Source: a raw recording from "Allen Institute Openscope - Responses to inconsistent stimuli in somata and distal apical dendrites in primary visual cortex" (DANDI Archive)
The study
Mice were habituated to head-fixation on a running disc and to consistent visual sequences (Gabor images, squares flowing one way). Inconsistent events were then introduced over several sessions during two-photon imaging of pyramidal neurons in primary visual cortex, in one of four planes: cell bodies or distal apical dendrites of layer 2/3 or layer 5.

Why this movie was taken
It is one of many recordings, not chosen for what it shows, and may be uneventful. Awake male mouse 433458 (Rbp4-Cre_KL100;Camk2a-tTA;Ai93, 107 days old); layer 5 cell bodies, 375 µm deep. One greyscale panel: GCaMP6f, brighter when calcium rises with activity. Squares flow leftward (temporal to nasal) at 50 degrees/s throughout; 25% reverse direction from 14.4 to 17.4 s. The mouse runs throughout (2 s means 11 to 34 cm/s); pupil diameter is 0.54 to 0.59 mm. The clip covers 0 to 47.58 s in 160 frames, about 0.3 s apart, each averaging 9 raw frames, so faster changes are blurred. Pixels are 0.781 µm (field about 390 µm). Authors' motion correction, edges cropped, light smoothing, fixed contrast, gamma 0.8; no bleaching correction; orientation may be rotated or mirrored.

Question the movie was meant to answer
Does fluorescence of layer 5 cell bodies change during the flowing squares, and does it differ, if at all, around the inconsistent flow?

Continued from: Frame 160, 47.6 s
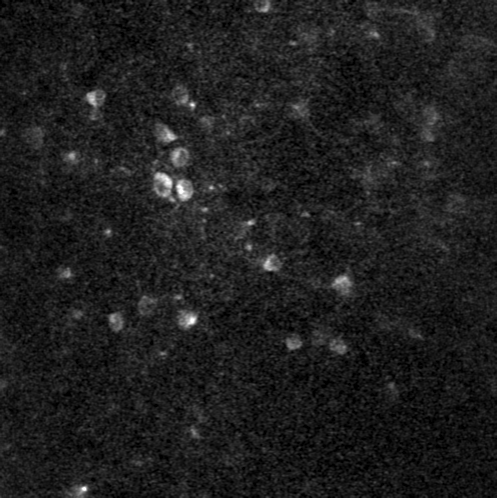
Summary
Layer 5 pyramidal neurons integrate local, feedforward and feedback input. Spiking opens calcium channels in soma and dendrites, so GCaMP6f brightens, then fades as calcium is cleared. Here they fired sparsely and in turn while the mouse ran. Under consistent flow, the central soma fired at 2.1 and 8.7 s, a large cluster neuron at 5.4 s, and a neuron bordering the cluster at 8.4 s with neurites lit for 100 µm or more. During the reversal, the central soma saturated at 15.9 s, the haloed spot across the cluster at 16.5 s, and the uppermost cluster neuron doubled at 17.1 s, without a visible population-wide rise. After flow normalised at 17.4 s, bursts continued: cluster neurons at 26.0, 28.1 and 38.6 s, the central soma at 30.5 s, two separate cells at 36.2 s, a diffuse, widely branched cell at 38.6 s, two distant cells at 41.0 s, and one of these again at 47.0 s. Between bursts, somata returned toward stable, unequal baselines. Thin neurites usually faded before somata, in line with the slower somatic kinetics reported for V1 layer 5 cells (PMC6974354), though dim neurites also drop below detection sooner.

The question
Partly. Layer 5 cell-body fluorescence clearly changes during the flowing squares: the central soma more than doubles at 15.9 s, and the uppermost cluster neuron roughly triples at 38.9 s. No difference is specific to the inconsistent flow. The central soma's rise during the reversal matches its rises at 2.1 and 8.7 s, as far as display saturation allows, and it fired again at 30.5 s. The edge soma and the haloed spot also fired before the reversal and after it. The uppermost cluster neuron rose at 17.1 s, but also at 8.1 and 38.9 s. Background fluorescence averaged the same in the 3 s of reversed flow as in the 3 s before, and the reversal did not stand out in how much of the field was active. A later session of the same mouse, also running, gave no clear rise at its reversal either. One reversal per clip, with running slowing from 32 to 18 cm/s around its onset here, cannot exclude small or cell-specific violation responses.

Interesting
1. Touching cluster neurons mostly burst separately (5.4, 26.0, 28.1, 38.6 s), perhaps because they receive different inputs or belong to different projection classes. The exception is 8.1 s, when the uppermost cell rose briefly as its bordering neighbour began to burst. I am confident of the separation of the large bursts, unsure of the cause. Neuropil-corrected correlations across sessions, with retrograde labelling, would test this.

2. In the soma below the haloed cell, dendrite bases outshone the body in four strong bursts (13.2, 25.1, 41.0, 47.0 s) and lost most of that excess within about a second. This could reflect faster calcium changes in small compartments, or local dendritic spikes. I am moderately confident of compartmental kinetics, but not of dendritic spikes. Fast multiplane imaging with simultaneous somatic recording could separate them.

3. Distant cells and neurites sometimes lit within about 0.3 s (22.4, 28.1, 34.7, 36.2, 38.6 s), then diverged. Shared arousal or running input could recruit selected subsets, but among 26 somata and spots followed here at most eight were up together, no more than time-shuffled traces give, and background fluorescence did not follow the 2 s running means. Chance overlap therefore suffices, and one cell's scattered dendrites could mimic synchrony. My confidence in shared input is low. Many more minutes, running and pupil traces at full rate, and volumetric tracing of the neurites would test it.

